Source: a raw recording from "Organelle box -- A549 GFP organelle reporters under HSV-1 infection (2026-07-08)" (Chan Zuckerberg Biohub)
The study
Live A549 human lung adenocarcinoma cells, each well carrying one GFP-tagged organelle marker, are left uninfected or given mCherry-tagged herpes simplex virus 1 (HSV-1) at MOI 3 and imaged on a spinning-disk confocal. For this marker there are 32 infected fields (wells B1, C1) and 18 uninfected control fields (A1, D1), with the same layout and fixed contrast. Fields of one well may overlap and are not independent replicates.

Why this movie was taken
It is one infected field of that collection, not chosen for what it shows. Top left: GFP-SEC61B, endoplasmic reticulum (maximum projection, which may not span the full cell depth). Top right: label-free phase, one plane. Bottom left: the virus's mCherry, which fills infected cells, one plane. Bottom right: Hoechst (DNA), one plane. Seven frames, at 0, 3, 6, 9, 12, 15 and 18 h after virus addition; 0.351 µm per pixel. Fluorescence is reduced in size and shown at gamma 0.7; the brightest parts can saturate. No bleaching, drift or focus correction. Cells can move, divide or detach unseen between frames.

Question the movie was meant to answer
Do the ER reporter, cell shape, nuclear DNA stain and viral mCherry signal change over 18 h after virus addition, and if so when and in which cells?

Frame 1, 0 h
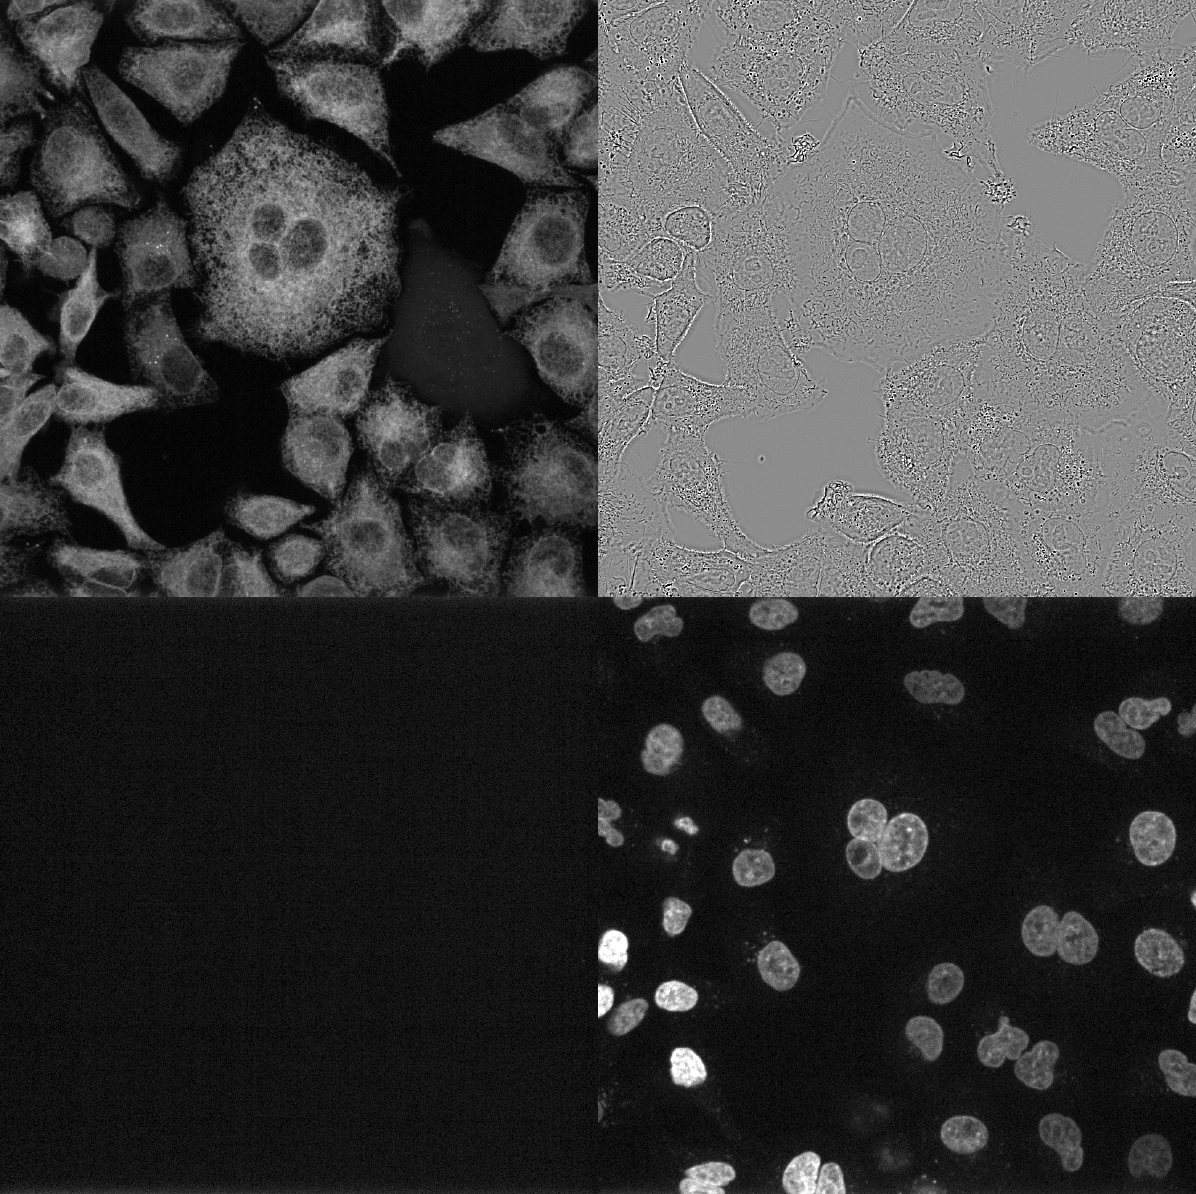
These A549 lung epithelial cells carry GFP-SEC61B, a tail-anchored subunit of the ER translocon, so the reporter maps the membrane where secretory and membrane proteins are made, and the nuclear envelope continuous with it. HSV-1 enters, delivers its genome to the nucleus, and transcribes and replicates it there. In other work, its replication compartments push host chromatin to the nuclear edge, capsids bud through the nuclear envelope, and viral glycoproteins are made at the ER. The experiment asks whether ER, cell shape and DNA stain change as viral mCherry accumulates, and in which cells.

At 0 h no cell shows mCherry above background, as expected before viral gene expression; this cannot tell us which cells virus has reached. The ER is densest around nuclei and opens into a peripheral network, clearest in a huge, flat cell with three nuclei. Since it predates any viral effect, that cell probably arose from failed division rather than virus-induced fusion. Its binucleate neighbour is spread normally but nearly lacks GFP, probably from weak reporter expression. Most cells are adherent, with textured chromatin and dark nucleoli. Two small rounded cells lie side by side, each with one compact, bright DNA mass of similar size facing the other; they are most likely daughters finishing mitosis, so the population is still dividing, although one frame cannot exclude dying cells.

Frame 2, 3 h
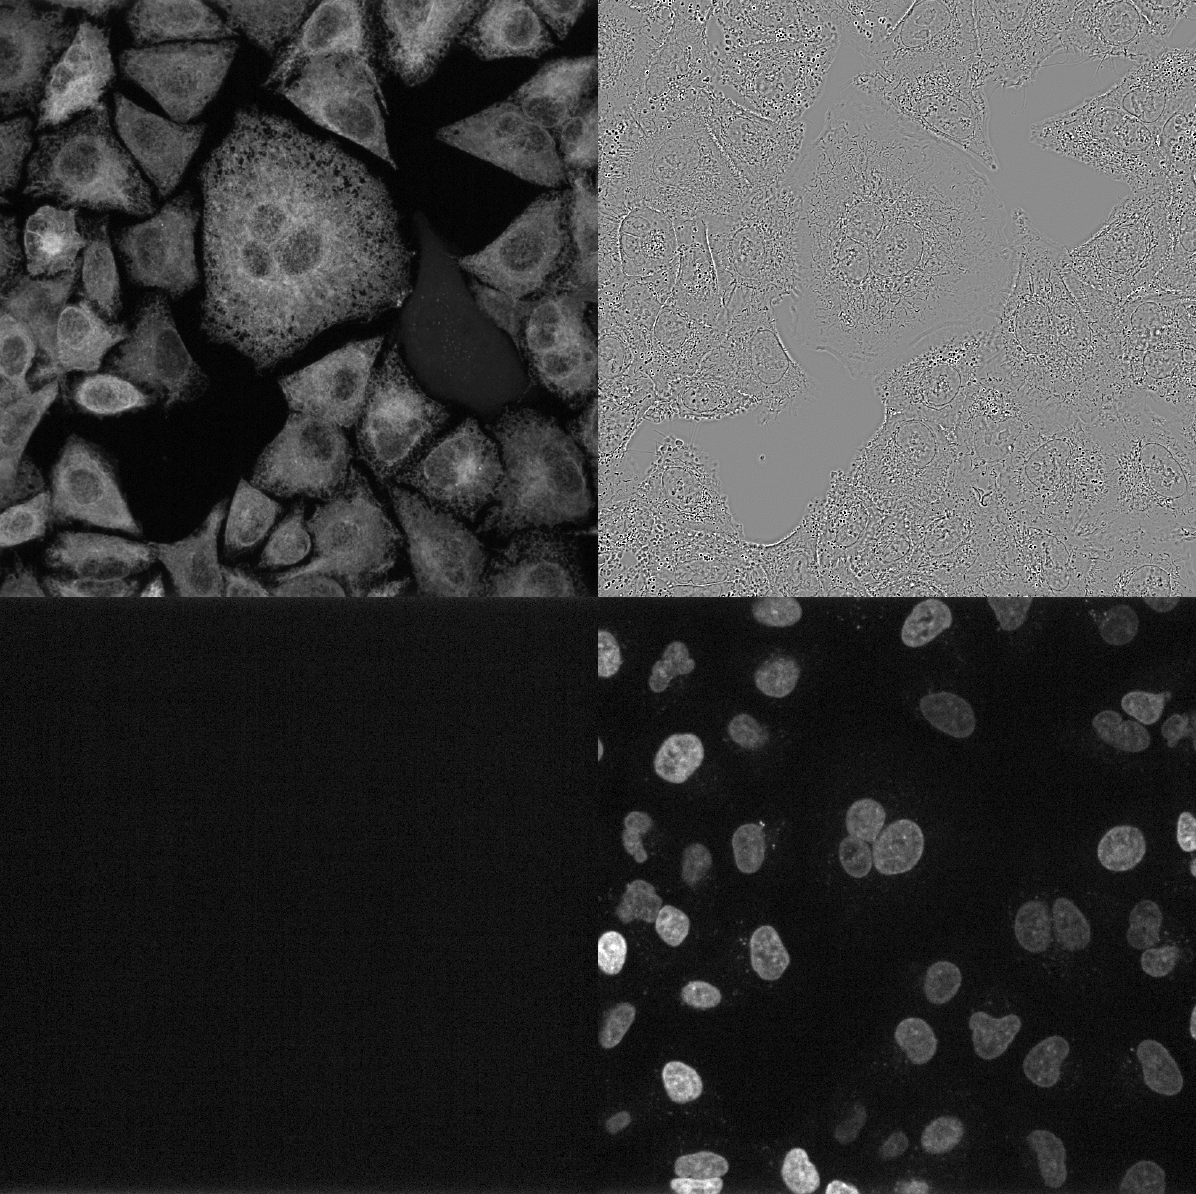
At 3 h the cells are still moving and spreading, and none shows viral mCherry above background. In other work HSV-1 begins transcribing its genome within the first few hours, so infection may be under way before enough reporter accumulates to detect.

The paired rounded cells have probably completed their division: their compact DNA has given way to two decondensed nuclei in flattened cells, about where daughters should settle, though the link is unseen.

A long-tailed cell beside the gap has pulled in its tail and become triangular, as migrating cells do. The trinucleate cell has drawn in parts of its margin and extends a thin, organelle-poor lamella. Its peripheral ER has coarser gaps, perhaps where other organelles displace it or sheets and tubules have rearranged. That could be remodelling during spreading or an early infection effect; one cell cannot decide. Other cells keep perinuclear ER and intact nuclei, without obvious chromatin margination.

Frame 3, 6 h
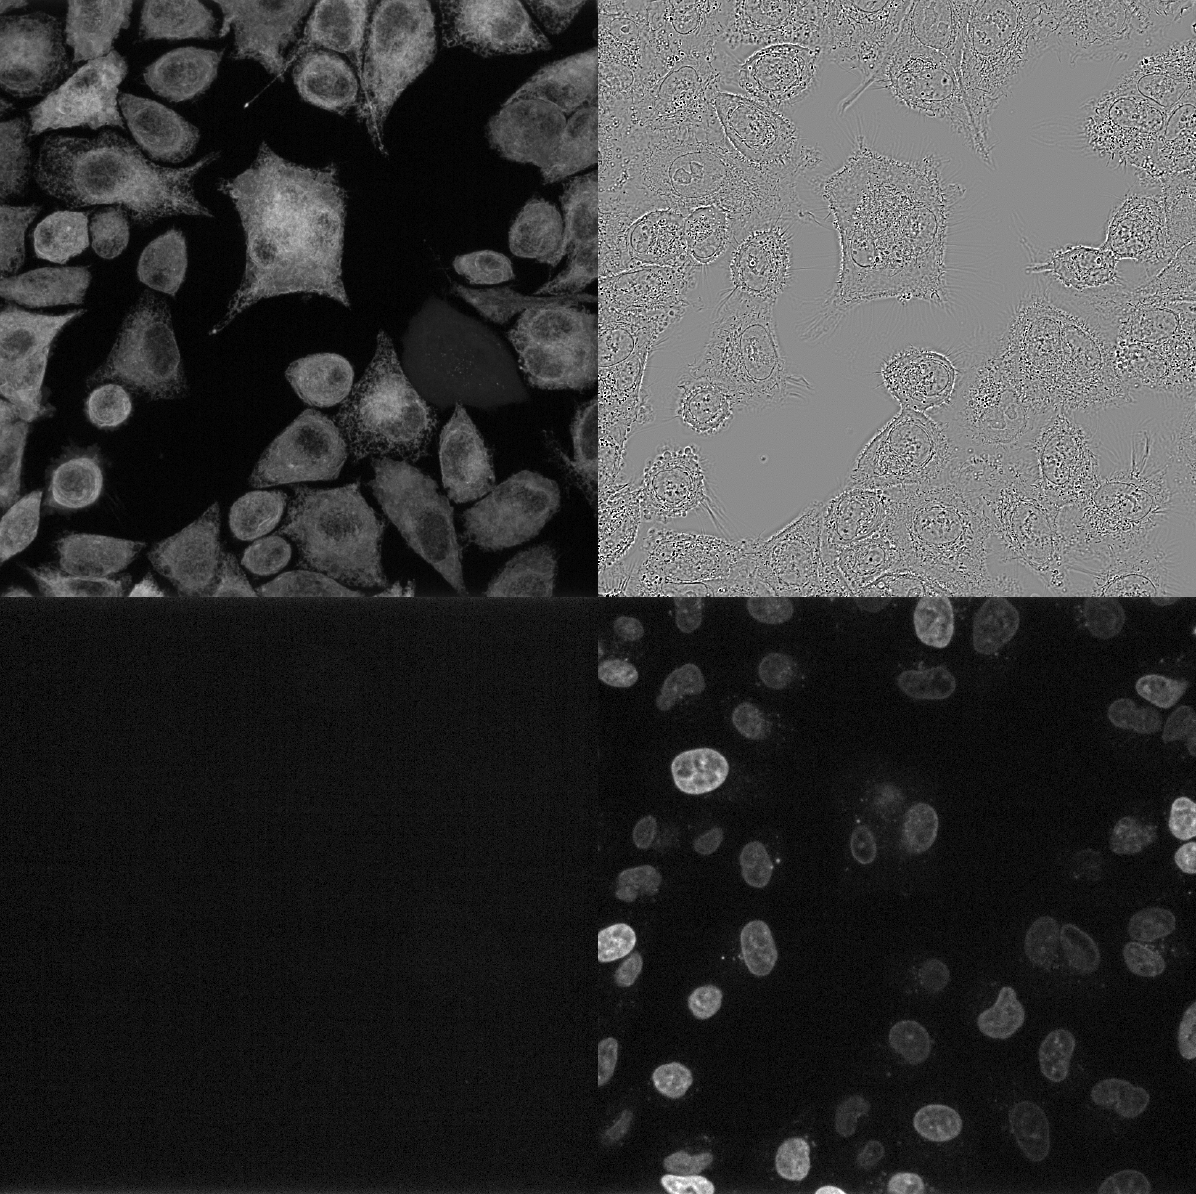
Many cells across the field are now losing their spread shape and pulling away from neighbours: GFP-positive cells covered about 79% of the field at 3 h and cover 63% now. Two other infected fields shrink over the same interval, while three uninfected fields keep spreading, so contraction goes with virus addition rather than with imaging. Rounding is a known HSV-1 effect that depends on how well infected cells hold their focal adhesions (PMC5215335), but the movie does not show which step triggers it here.

The trinucleate cell has contracted most. Its broad lamella is gone, and concave edges run between corners and fibres still anchored to the substrate, as if contractile tension is beating adhesion. Its ER is packed into a smaller, probably thicker body, so the brighter projection need not mean more SEC61B. Several smaller cells have rounded up with decondensed nuclei ringed by ER, which argues against mitosis.

The first viral product is just emerging. The GFP-poor binucleate cell, still spread, and a rounded cell near the top carry a very faint mCherry excess, while the trinucleate cell and others remain at background. Those two also have a paler nuclear interior and denser Hoechst rim, so chromatin displacement may begin as the reporter becomes detectable. Most other nuclei stay textured.

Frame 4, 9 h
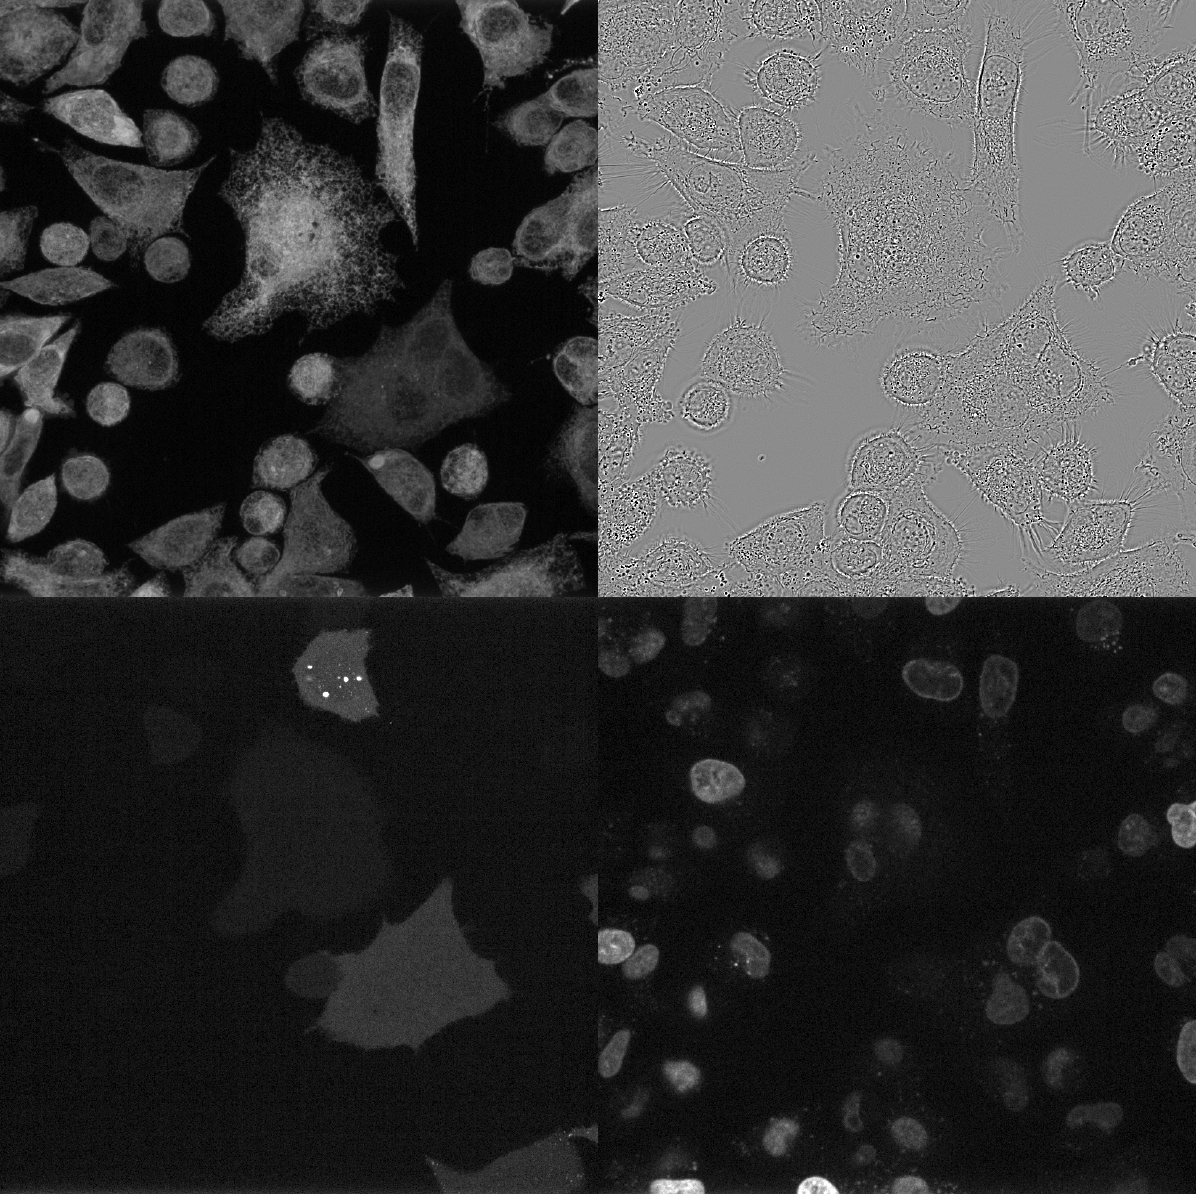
Viral gene expression is now unmistakable in several cells, and two cells have apparently fused since 6 h. The GFP-poor binucleate cell and its GFP-rich neighbour have been replaced by one broad cell with three nuclei, SEC61B between the two former levels throughout, and even mCherry to its margins. Mixing of the two cells' ER would explain this; simple overlap would leave the bright ER confined. The binucleate partner was already faintly mCherry-positive before they joined and the GFP-rich one was not, so an infected cell probably merged with a neighbour at an earlier stage or not yet infected. HSV-1 glycoproteins at the cell surface are known to drive such fusion.

mCherry is strongest in the cell near the top, where bright foci lie mostly inside the Hoechst outline, suggesting nuclear assemblies or aggregates of viral product. Its nucleus, two of the fused cell's and that of a newly elongated cell look pale with a denser rim, as expected if replication compartments displace chromatin.

The original trinucleate cell, now faintly mCherry-positive, has respread with a lacy peripheral ER, so its 6 h contraction was reversible. More small cells are round, mostly without detectable mCherry, although the single plane may undersample them. Rounding therefore does not simply track reporter level.

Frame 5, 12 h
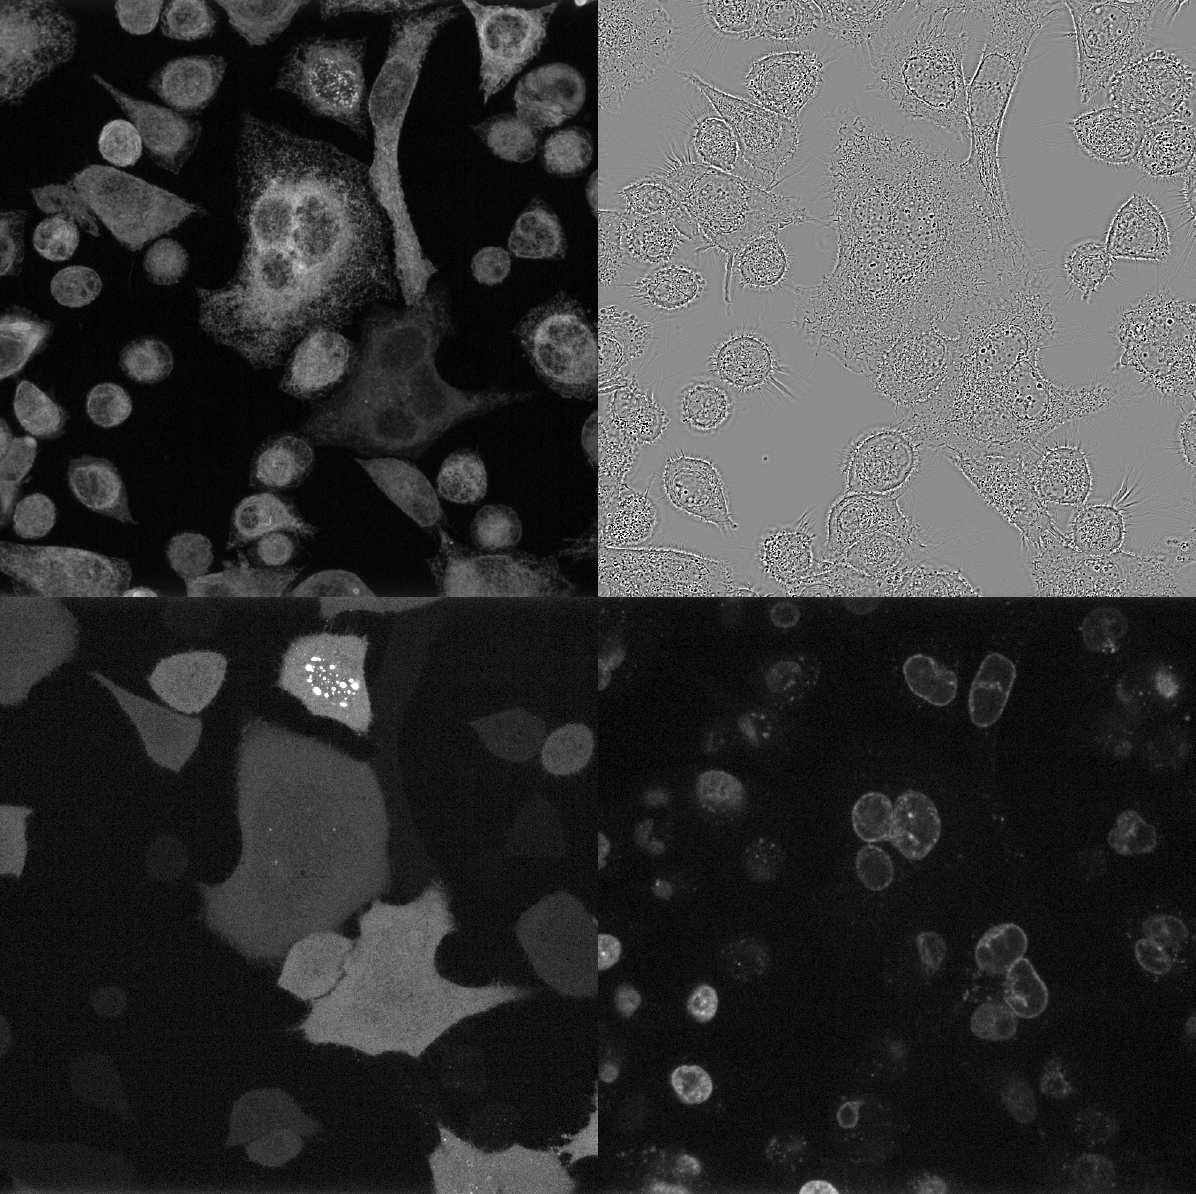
Between 9 and 12 h viral gene expression spreads through the population and intensifies, but cells remain far out of step, as in other work where onset differed by more than 3 h between cells given the same virus (PMC5671993). mCherry rises strongly in the fused cell, the original trinucleate cell and several others that were at background, while many rounded cells remain faint or negative.

Nuclei are reorganizing most clearly in large, spread cells. The trinucleate cell's three nuclei now have paler interiors and Hoechst-bright rims, occupy somewhat more area than at 3 h, and are crowded by ER. Expanding replication compartments would explain this, though flattening into the focal plane contributes. The elongated cell has a stronger rim with barely detectable mCherry, so chromatin displacement need not await high reporter.

The top cell now shows a second organelle change: SEC61B has gathered into bright granules over its nucleus, where mCherry foci have also multiplied. The two patterns do not coincide, so the granules are not simply viral signal leaking into the GFP image; the nuclear envelope or adjoining ER is probably being folded or thickened. A few small mCherry foci also appear in the trinucleate cell's nuclei. The fused cell and its small positive neighbour still keep a sharp boundary, so contact between infected cells does not guarantee fusion.

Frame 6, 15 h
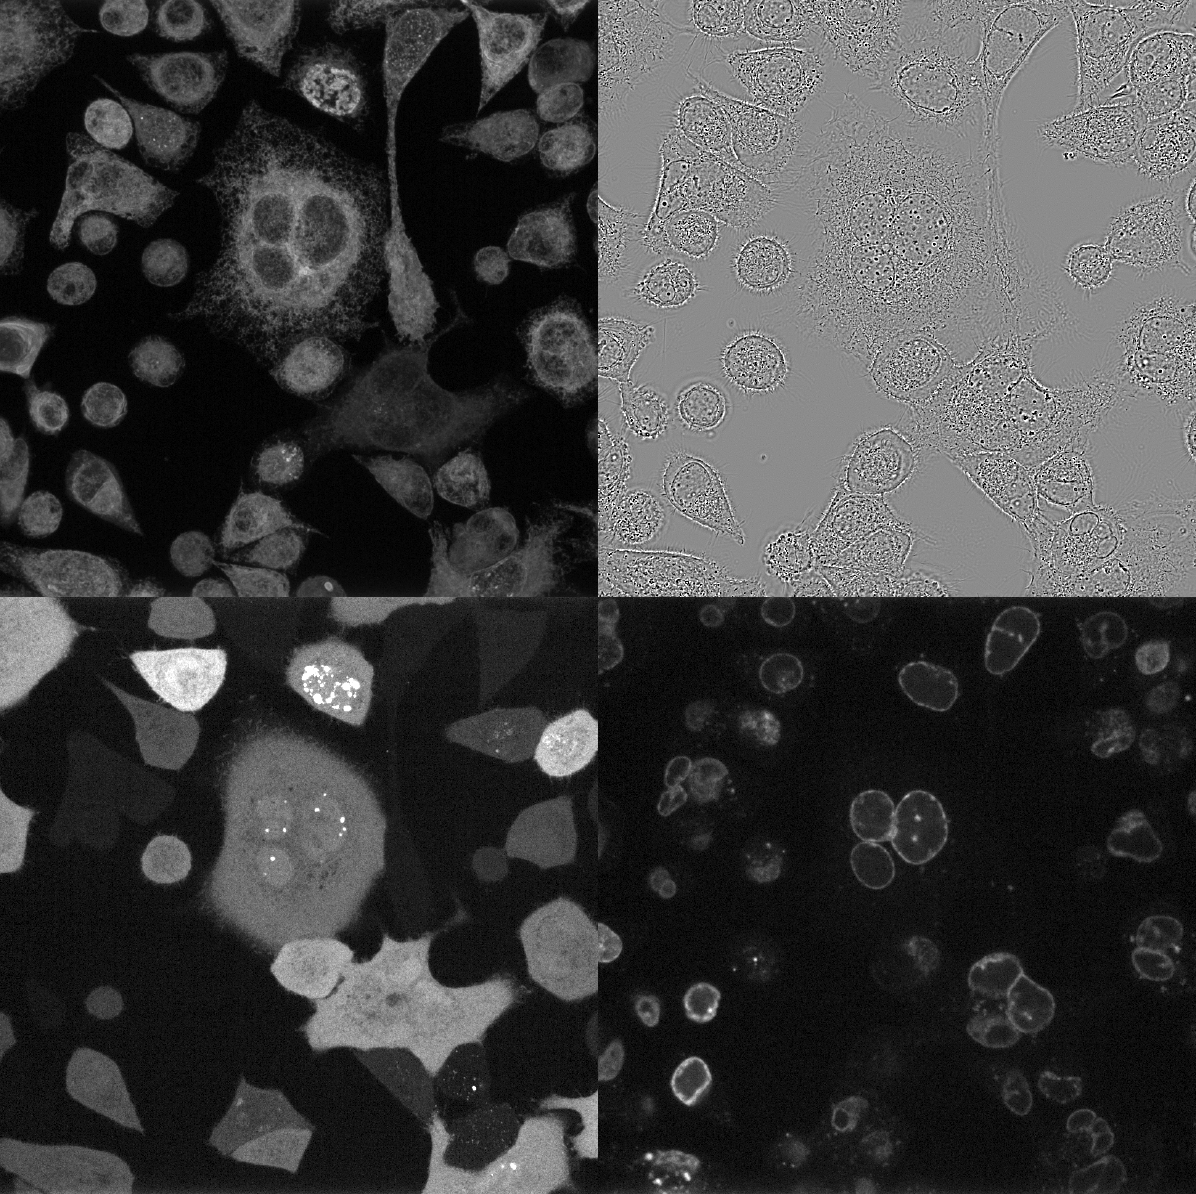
Infected nuclei are now accumulating viral product as well as remodelling. In the trinucleate cell, whole-cell mCherry rises, all three nuclei become slightly brighter than the cytoplasm (about 1.2-fold where measured), and the few small foci of 12 h become brighter and more numerous inside their Hoechst outlines. They could be assembly sites or aggregates of a viral protein; in other work tagged capsid protein can aggregate in nuclei (PMC3432071), but this tag is not specified. Its chromatin forms thinner, smoother rims around emptier, larger nuclei, and more small cells show such rims, consistent with expanding replication compartments. Its ER stays dense around the nuclei and lacy outside, while SEC61B granules over nuclei spread from the top cell to a few others, including the elongated cell.

A second fusion has probably occurred. A flat cell left of the trinucleate one had one large nucleus and two small neighbours at 12 h; it now contains two extra small, rimmed nuclei, has uniform faint mCherry, and one neighbour is no longer separate. Overlap is less likely but not excluded.

Infection remains asynchronous: a cell near the top brightens several-fold, while the elongated cell stays barely positive as its middle thins to a strand, probably through retraction. One cell round since 9 h goes from nearly negative to clearly positive, so rounding can precede detectable reporter. The first fused cell's boundary with its small neighbour persists.

